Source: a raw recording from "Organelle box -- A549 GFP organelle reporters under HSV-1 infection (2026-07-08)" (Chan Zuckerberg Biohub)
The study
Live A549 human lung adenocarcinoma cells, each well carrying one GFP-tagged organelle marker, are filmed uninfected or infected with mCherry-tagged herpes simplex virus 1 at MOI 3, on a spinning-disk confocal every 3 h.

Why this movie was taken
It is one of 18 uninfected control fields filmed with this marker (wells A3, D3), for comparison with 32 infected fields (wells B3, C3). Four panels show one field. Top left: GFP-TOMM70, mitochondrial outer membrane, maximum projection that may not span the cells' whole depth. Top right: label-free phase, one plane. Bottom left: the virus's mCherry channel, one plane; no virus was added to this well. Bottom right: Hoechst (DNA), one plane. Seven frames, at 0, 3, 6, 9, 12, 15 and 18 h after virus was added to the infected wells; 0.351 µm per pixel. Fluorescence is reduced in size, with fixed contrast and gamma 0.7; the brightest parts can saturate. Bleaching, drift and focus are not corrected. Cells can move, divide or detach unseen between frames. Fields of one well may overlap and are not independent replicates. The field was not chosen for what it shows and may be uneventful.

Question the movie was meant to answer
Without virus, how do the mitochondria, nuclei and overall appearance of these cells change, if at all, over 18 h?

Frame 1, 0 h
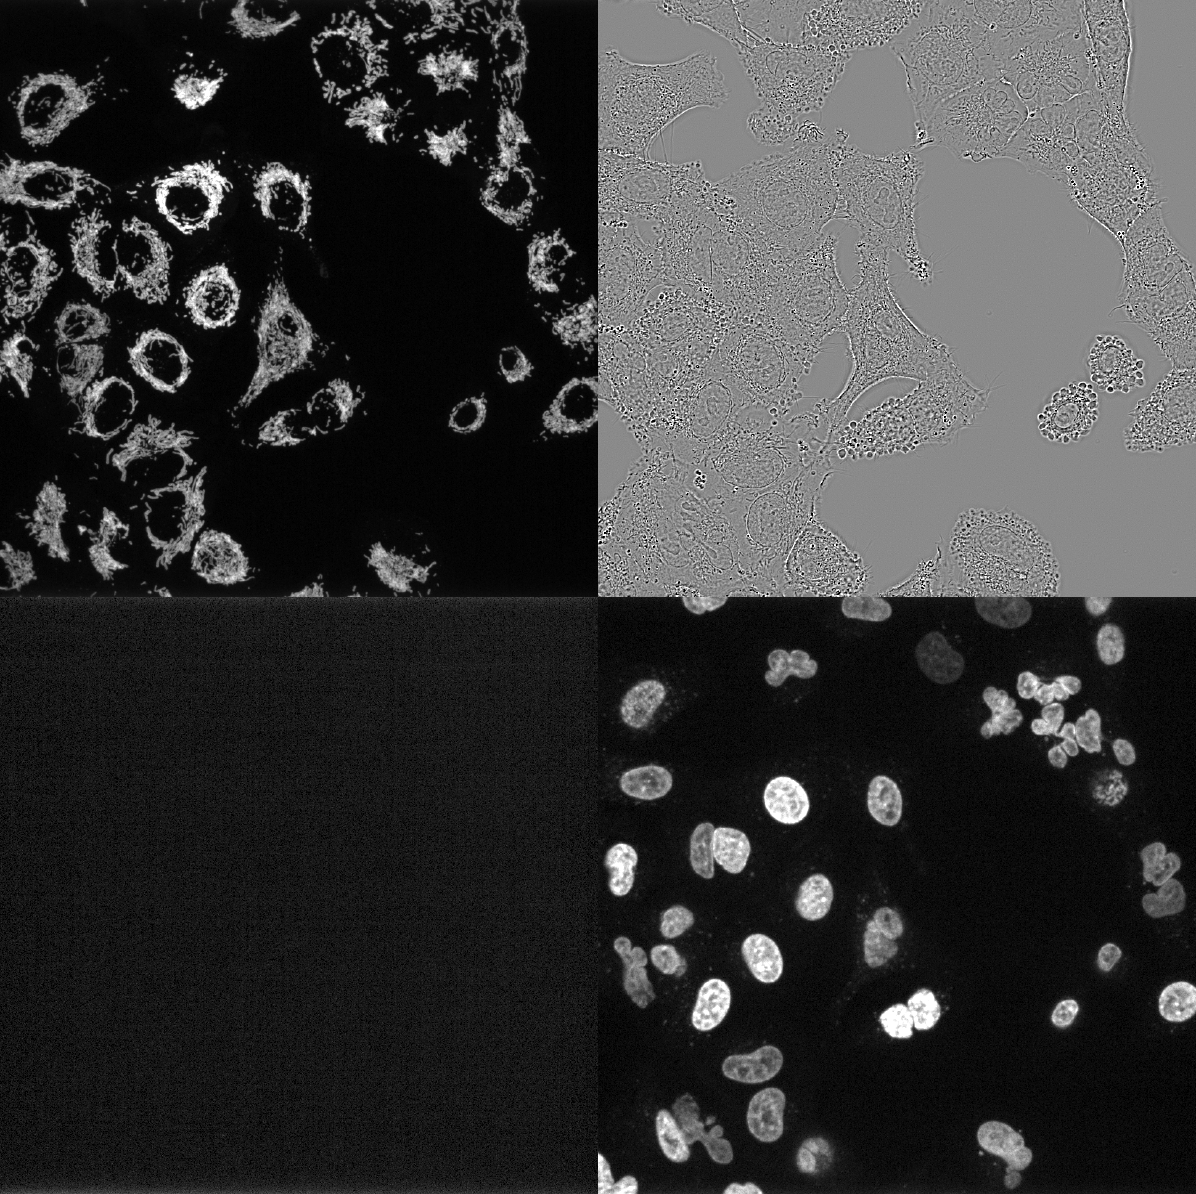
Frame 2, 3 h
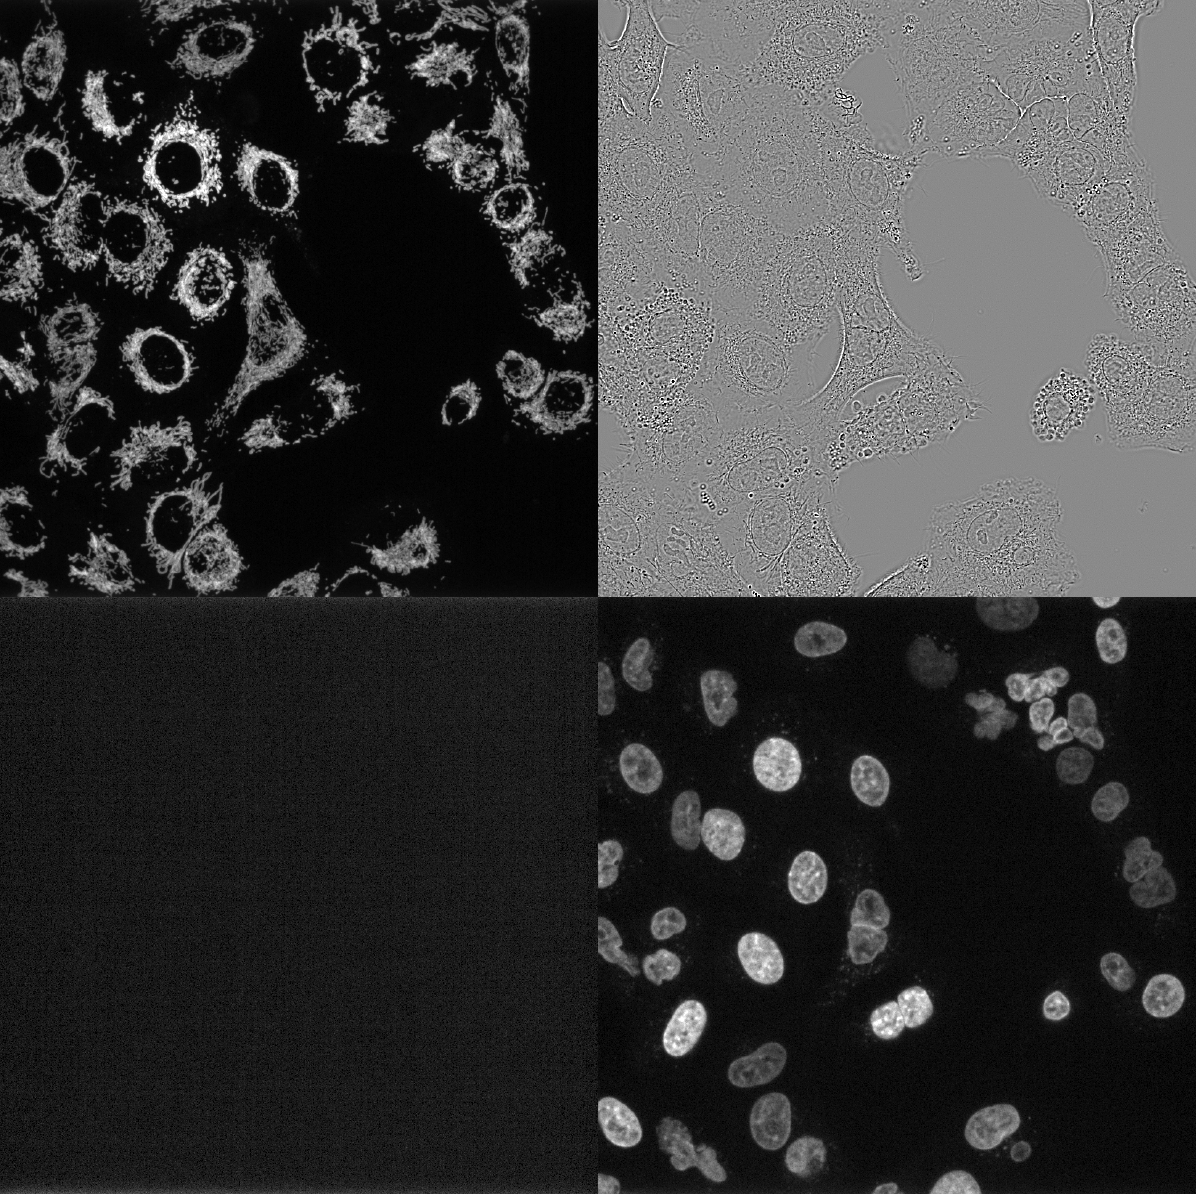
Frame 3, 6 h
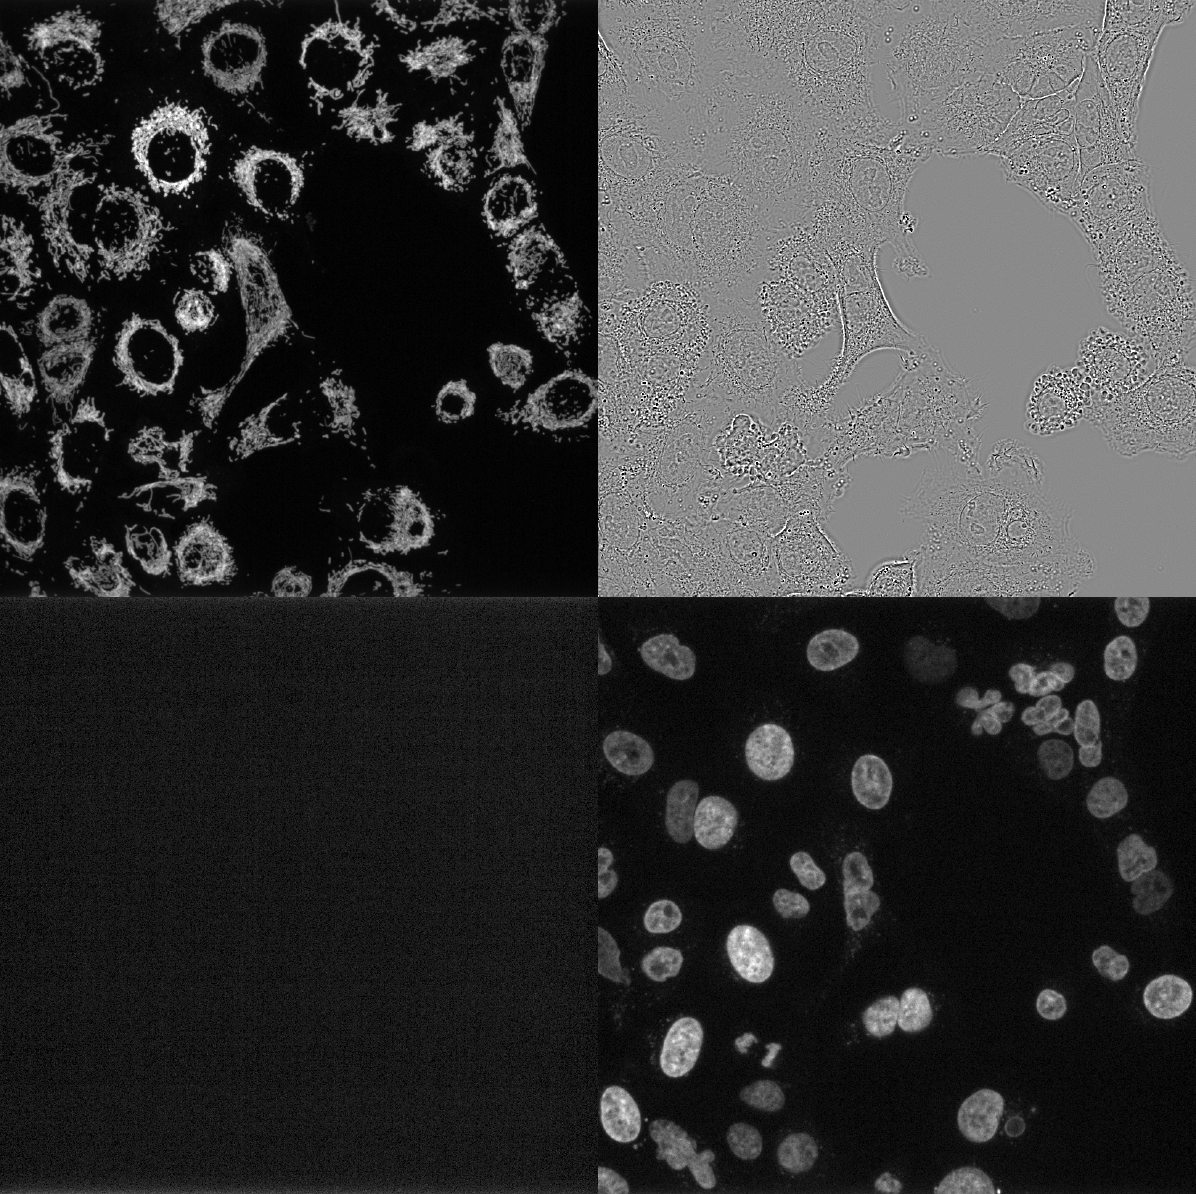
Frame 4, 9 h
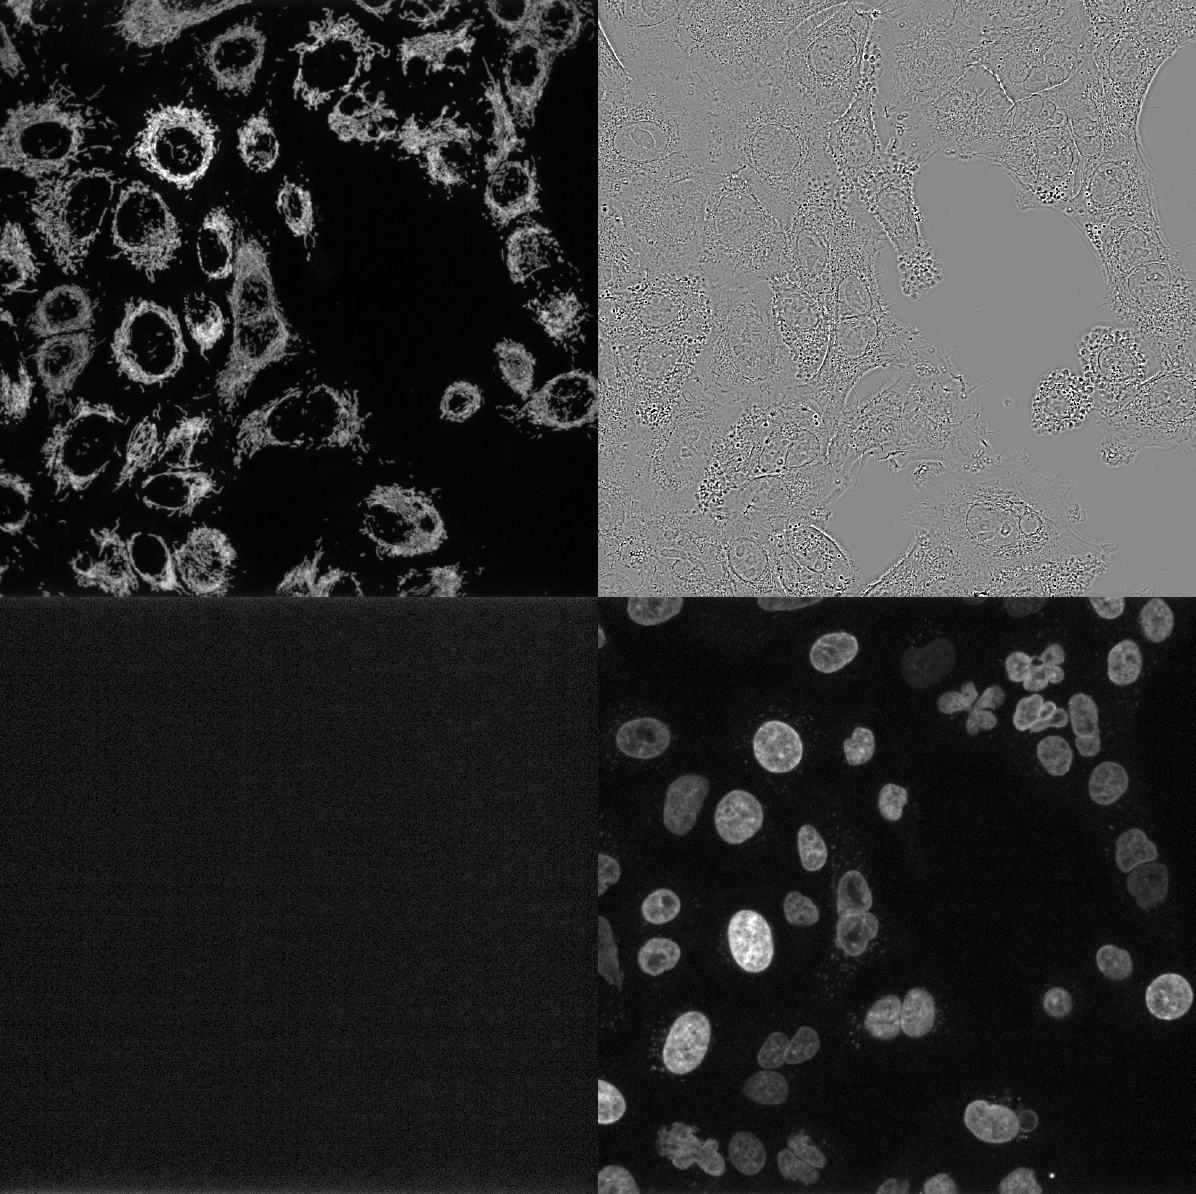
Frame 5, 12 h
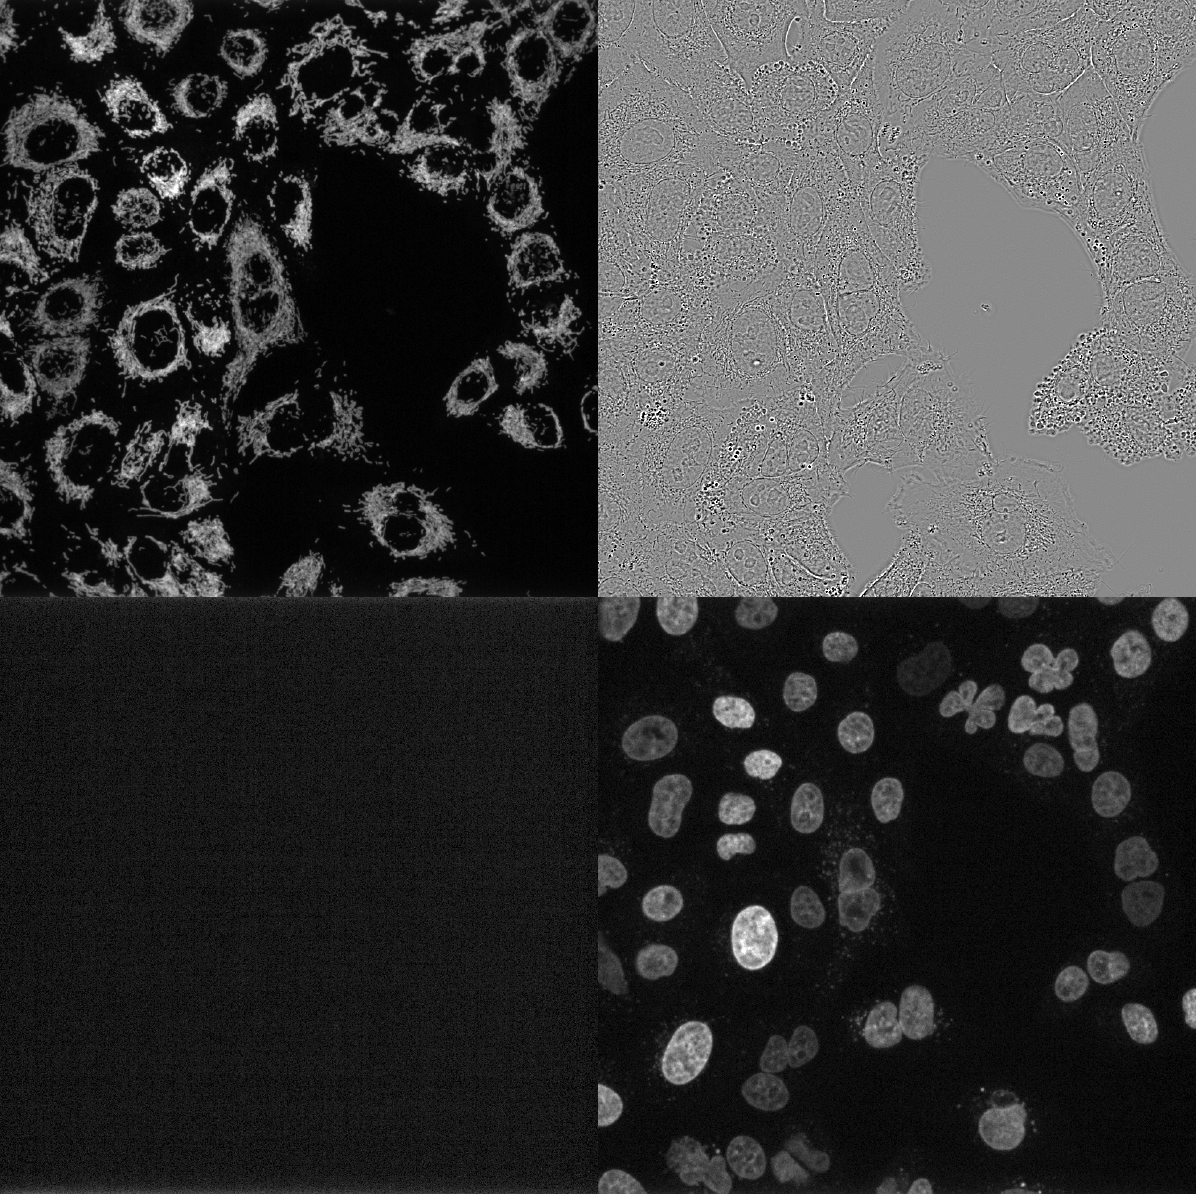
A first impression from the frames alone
Cluster of neighbouring cells keeps radially lobed nuclei for 18 h while cells around it divide. Seen: several adjacent nuclei are deeply lobed at 0 h. At least two or three remain so at 18 h, one opening into a four-petalled flower with its lobes joined near the centre. None of these persistent nuclei is replaced by a daughter pair, while many other cells are. A similarly lobed nucleus in the upper-left sheet and some at the right margin smooth out, so incomplete spreading alone explains the persistent ones poorly. Known: failed mitosis or mitotic slippage can leave lobed polyploid nuclei, and microtubule pulling or weak lamina can fold nuclei around the centrosome. Inference: their grouping suggests a small clone with an inherited defect, or shared local history. The petals opening without separating suggest one envelope flattening around a fixed central point.

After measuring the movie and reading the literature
Four neighbouring uninfected cells keep lobed nuclei 18 hours
In one uninfected lung-cancer field, four touching cells kept lobed nuclei for 18 hours without dividing, two of them as four-petalled flowers; this looks like a known cancer-cell abnormality, and the idea that they are one clone was not tested and its clustering evidence weakens when crowding is allowed for.

Four touching cells in one uninfected field keep abnormal nuclei from 0 to 18 h: 4 of 4 remain undivided and non-round, 3 of 4 are multilobed, and two (L and T) are four-petalled flowers. L and T have solidity 0.72-0.83 and 0.79-0.85 throughout. T starts as a crescent of lobes and opens into a flower; L is four-lobed by 6 h. The observation stands.

The interpretation needs tests that cannot be run here: lineage, ploidy, and a centrosome or cytoskeleton marker. No birth of these cells was filmed. Clone, defect and central point are therefore untested.

Three supports weaken when measured. L and T grow by 66-69%, but smooth nuclei tracked in the same field grow by about 54-80%, so opening needs no special process beyond growth and flattening. Nuclei in the field rise by only about 23% in 18 h, so four cells not dividing has a chance of about 0.35. Grouping looks strong against a uniform null (5 lobed pairs within 21 µm, 0.51 expected, p about 0.001), but it was tested after being seen. Allowing for crowding gives p=0.009-0.07, or 0.08-0.23 under a harsher null that partly counts the cluster against itself, and omitting one cell can raise p to 0.05. In favour of kinship, L and T areas stay within 6.3%, the closest of 21 pairs; this is one pair.

The cluster appears in 0 of 3 other control movies; one has a single persistent lobed nucleus. One of 2 infected movies has a lobed group at 0 h that soon smooths. A dense island in D3_4 has round nuclei, so crowding alone is a poor cause.

Mitochondria lie on the concave side of L in 6 of 7 frames and of T in 4 of 4 usable frames. L at 18 h and C at 12 h are opposite, and other fields show little.

Could the imaging make this? Hoechst is one plane, not a projection or average, so a thin joint may look broken and lobes above or below are missed; overlap could mimic lobes in C and R. Repetition over 7 frames, continuous chromatin and phase borders make that unlikely for L and T. GFP is a maximum projection, so mitochondria over or under the nucleus may look to lie between lobes. Three-hour gaps hide fast changes.

Nearest in print, opened: slippage-born tetraploid nuclei stay deformed by microtubules (PMC13672370); vimentin gathers at concavities of lobulated nuclei (PMC11647624). This is one new example of known cancer-cell nuclear lobulation, untreated and followed live, with its cause open.

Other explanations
1. Sister cells or a small clone sharing one aberrant mitosis or defect (about 20%; compatible with the main explanation). For: 4 touching cells; L and T areas stay within 6.3% over 7 frames, the closest of 21 pairs among L, T and five smooth tracks (next 12.6%). Against: only one pair, chosen after seeing it; the cluster test fails under the strong crowding null (p=0.08-0.23) and depends on single cells; no birth or division seen.
2. Mitotic slippage with tetraploidy specifically (about 15%). For: such nuclei stay deformed in print. Against: at 0 h L and T (172, 171 µm²) are near the smooth median (178); at 18 h 285-289 exceeds the 90th percentile (229), but a tracked smooth nucleus reaches 300. Ploidy is untested.
3. Crowding or incomplete spreading as the whole cause (about 20%). For: lobed nuclei are in denser places; the right-margin nuclei and the B3_3 group smooth. Against: these four stay lobed for 18 h, and a denser island in D3_4 has small round nuclei.
4. Vimentin rather than microtubules at the concavity: cannot be separated.
5. Overlapping cells or fragments in one plane (about 5% for L and T; higher for small lobes of C and R): continuous chromatin and phase borders argue against it.

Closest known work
Nearest: PMC13672370 (passages opened). Induced mitotic slippage gives soft tetraploid nuclei deformed by microtubules; shapes stay abnormal into the next G2 and, in p53-depleted RPE-1, over several cycles. Same: persistent low solidity. Differs: ours are untreated A549, ploidy and origin unknown. Left as new: one example of 4 adjacent cells, two with flower nuclei, followed for 18 h without treatment.
PMC11647624 (passages opened): about 20% of untreated MDA-MB-231 nuclei are lobulated, vimentin gathers at the concavity, nocodazole had no effect; in A549, vimentin loss largely prevents TGF-beta-induced dysmorphia. Differs: no long-term fate or clustering in the passages read.
PMC7072206 (passages opened): excess TPX2 leaves microtubules at mitotic exit and gives doughnut nuclei. Differs: overexpression, doughnut shape.
PMC10308086 (passages opened): excess lamina area held in folds smooths on spreading. Explains the smoothing nuclei, not the persistent ones.
PMC8534263 (abstract only): ZO-2 knockdown MDCK cells have lobulated nuclei.

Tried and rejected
- Nuclear growth as a sign of polyploidy: L and T match smooth nuclei in the field.
- Hoechst area times mean as DNA content: single plane, stain uneven and falling with time.
- Solidity counts as a frequency of lobed nuclei across movies: touching nuclei merge.
- Arrest from non-division: about 0.35 by chance at the field's net rate.
- Mitochondria on the concave side as a general rule: weak or absent in other fields.
- Large-cell divisions in A3_8 as a source of lobed nuclei: daughters were only bean-shaped or mildly irregular.
- Uniform-null clustering as proof of a clone: weakened by crowding nulls and leave-one-out.
- A search on donut nuclei and centrosome separation could not run, no searches left.

